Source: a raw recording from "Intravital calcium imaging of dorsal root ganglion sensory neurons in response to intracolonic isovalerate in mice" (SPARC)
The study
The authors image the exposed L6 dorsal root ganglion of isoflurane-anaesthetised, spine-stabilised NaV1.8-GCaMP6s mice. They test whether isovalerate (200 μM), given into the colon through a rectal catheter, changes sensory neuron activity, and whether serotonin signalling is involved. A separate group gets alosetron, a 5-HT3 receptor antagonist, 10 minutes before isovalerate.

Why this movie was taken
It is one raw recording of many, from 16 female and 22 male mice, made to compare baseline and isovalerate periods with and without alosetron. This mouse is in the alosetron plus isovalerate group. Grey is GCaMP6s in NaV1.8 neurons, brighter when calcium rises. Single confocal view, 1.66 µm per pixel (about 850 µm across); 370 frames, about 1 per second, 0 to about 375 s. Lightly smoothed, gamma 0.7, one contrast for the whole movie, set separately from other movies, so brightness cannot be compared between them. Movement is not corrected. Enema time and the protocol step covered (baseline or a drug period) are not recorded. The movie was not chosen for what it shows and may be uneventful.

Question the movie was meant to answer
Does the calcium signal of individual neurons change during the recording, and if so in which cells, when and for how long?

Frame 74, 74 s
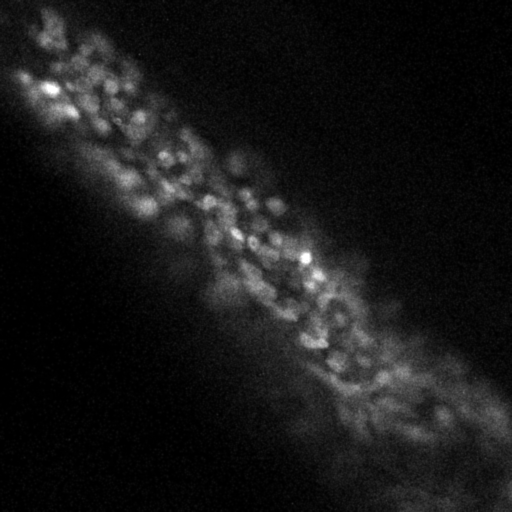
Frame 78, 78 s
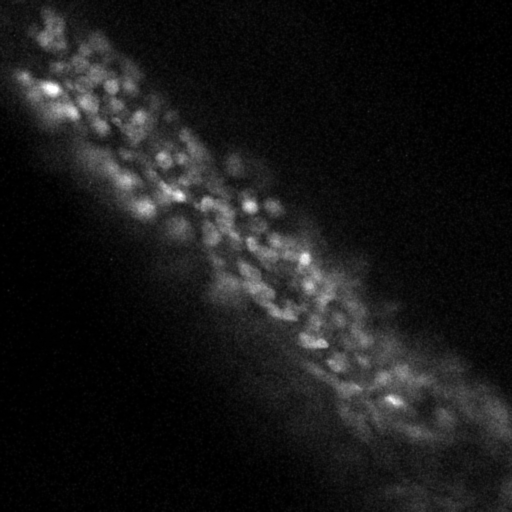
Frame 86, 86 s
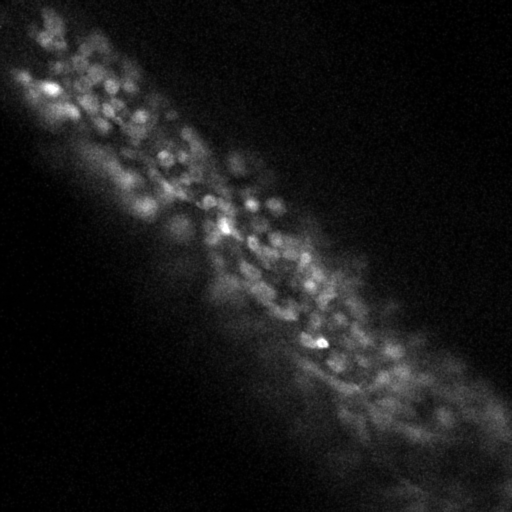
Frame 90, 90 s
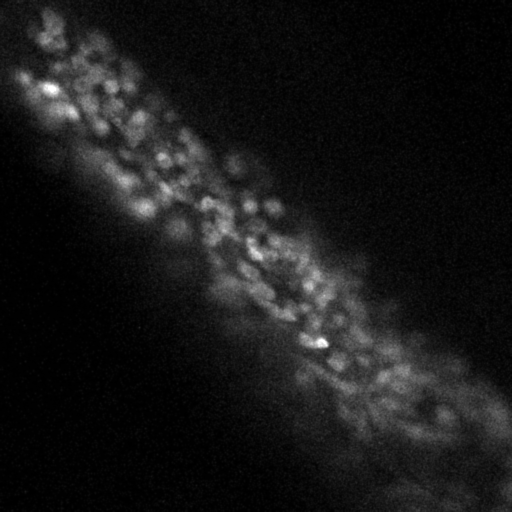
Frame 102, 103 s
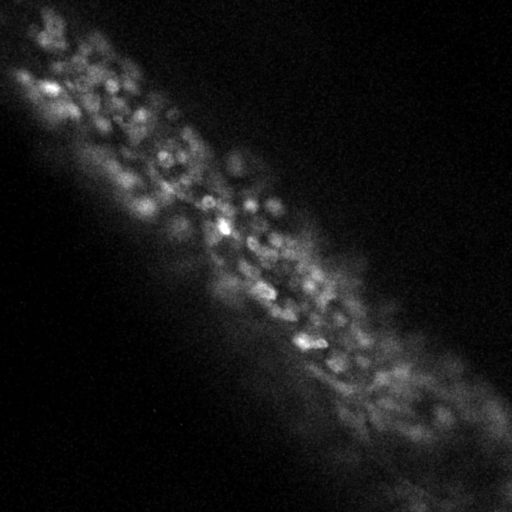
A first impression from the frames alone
Two surges recruit overlapping scattered neurons, several of which barely fire otherwise. Seen: about 17 cells start strong transients at 68-78 s and more than a dozen at 191-202 s. About nine take part in both, against a background of roughly five onsets per 10 s. The members are spread over nearly half a millimetre and many non-members lie between them, so direct spread through neighbouring cells explains this poorly. Inference: the members share something invisible here, such as one organ, one nerve branch, or sensitivity to one mechanical or vascular event. Known: viscera contract in bouts, and afferents to one organ are scattered in a ganglion. The trigger is unknown.

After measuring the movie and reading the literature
Quiet, scattered sensory neurons fire together twice
In one anaesthetised mouse, about two dozen scattered sensory nerve cells of a ganglion that serves the pelvis lit up together within seconds, twice and two minutes apart, and seven cells that were nearly silent for the rest of the recording joined in both times; what set them off was not recorded.

Neurons in a sensory ganglion largely act independently, so when scattered ones fire together the likely reason is that something reached all of their endings at once. The cause could not be tested here: pressure, movement, enema timing and drug step are unrecorded.

What is seen is two surges. Of 77 active cells, 28 began transients in frames 69-79 and 24 in frames 190-200, against a background of 6-7. Independently shifting every trace gave at most 22. At a stricter threshold the second surge (18) still passes the 95th percentile (14) but not the shuffle maximum (19). The image did not move: local shifts were at most 0.5 pixel and brightening far outweighed dimming. Inverted traces never gave more than 9 cells per window. The decoded movie is a single plane, smoothed, gamma-adjusted and clipped. Smoothing could blend touching cells, and clipping lowers peaks, but neither could make soma-shaped transients hundreds of micrometres apart start together. A cell leaving the plane could be miscalled silent, though no such shift was found at the surges.

Seventeen cells joined both surges, but this number alone means little. Active cells are caught twice anyway: expectation is 13-14 (p 0.04-0.13), and in strict windows 13 are seen against 11.1 (p=0.23). What stands out is quiet cells. Seven of the 17 had at most one event elsewhere (1.8 expected, p=0.002) and four had none. Strict windows give six against 1.4 (p=0.001), and three control window pairs give none. Five of the seven stay below 3 sigma for the rest of the movie, while reaching 5-35 sigma in the surges.

Members span 727 um and are no closer than random active cells. An apparent shared onset order fades when the generally active cells are removed (rho 0.36, then 0.08), so it is dropped. Smaller echoes after each surge were seen but not tested.

Among five other movies, one has a sharp surge, once. None has two strong surges, and repeat recruitment of quiet cells is not replicated.

The best explanation is a shared peripheral event: a pelvic contraction or pressure rise, or enema, handling or a small movement. Known L6 maps, with most colorectal classes spread widely, allow this. Vessel-triggered cluster firing, the nearest known result, involves adjacent cells in injured ganglia and was absent in sham mice. A ganglion-wide vascular pulse, systemic drug effect or central cause remains open. The quiet cells may simply share a high threshold.

The record does not mention synchrony. What remains new is narrow: seven quiet, scattered cells recruited twice in one movie.

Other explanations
1. Movement or focus artefact: local shifts at most 0.5 px, few dimming pixels, soma-shaped changes. About 3%.
2. Chance coincidence of independent firing: synchrony exceeds circular shuffles. Under 2% for the surges. For the total overlap, general activity plus two busy moments is a sufficient account (p 0.04-0.23); it does not account for the 7 near-silent shared cells (p 0.002).
3. Local spread or vascular cluster firing (Xie et al.): predicts neighbouring cells; members are no closer than random active cells, and sham mice showed none. But laminectomy is a surgical exposure, and a ganglion-wide vascular pulse would not need clustering. About 12%.
4. Systemic or central cause (drug, anaesthetic lightening, dorsal root reflexes): untested. About 12%.
5. Enema, catheter or twitch: fully compatible, timing unrecorded; included in the shared peripheral drive at about 35%.

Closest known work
Nearest opened: PMC12140901 (Xie et al., Neuron; passages read), synchronous 'clustered firing' of DRG neurons in vivo. Same: groups of DRG neurons activating together in brief sporadic events. Differs: adjacent cells, nerve-injured ganglia, none in sham controls, tied to vessel motion. Left as new: a scattered surge without deliberate nerve injury, repeated once, with 7 near-silent cells in both; one movie.
PMC6513768 (passages read): ex vivo L6 responses to colorectal distension; three of four colorectal afferent classes spread through L6, high-threshold muscular clustered caudally. Differs: applied stimulus, ex vivo.
PMC6625980 (passages read): in vivo DRG imaging; firing episodes correlate with flinching after formalin; no such ensemble in the passages read.
PMC11017743 (passages read): in vivo spontaneous DRG activity; notes that imaging could examine coordinated firing.
PMC3791392 (passages read): simultaneous transients along single rectal afferent endings under stretch.
PMC7418536 (passages read): rectal nerve bursts near colonic motor complexes ex vivo; enteric viscerofugal activity, loose parallel.
Not readable: PMC8776619 (Zheng et al. 2022), known only through its citation in a check. Seen in searches, not opened: PMC7991386, PMC5106201, PMC9539274.

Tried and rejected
Rejected as causes: motion, focus, duplicated frames, neuropil. Rejected as claims: total overlap above chance (p 0.23 in strict windows); reproducible onset order (rho 0.08 among 9 quieter cells); spatial clustering; a regular rhythm (weak, inconsistent autocorrelation lags); pairwise correlation beyond the max-pair null; two strong surges in other movies (0 of 5). The first registration call failed on a software argument and was rerun.

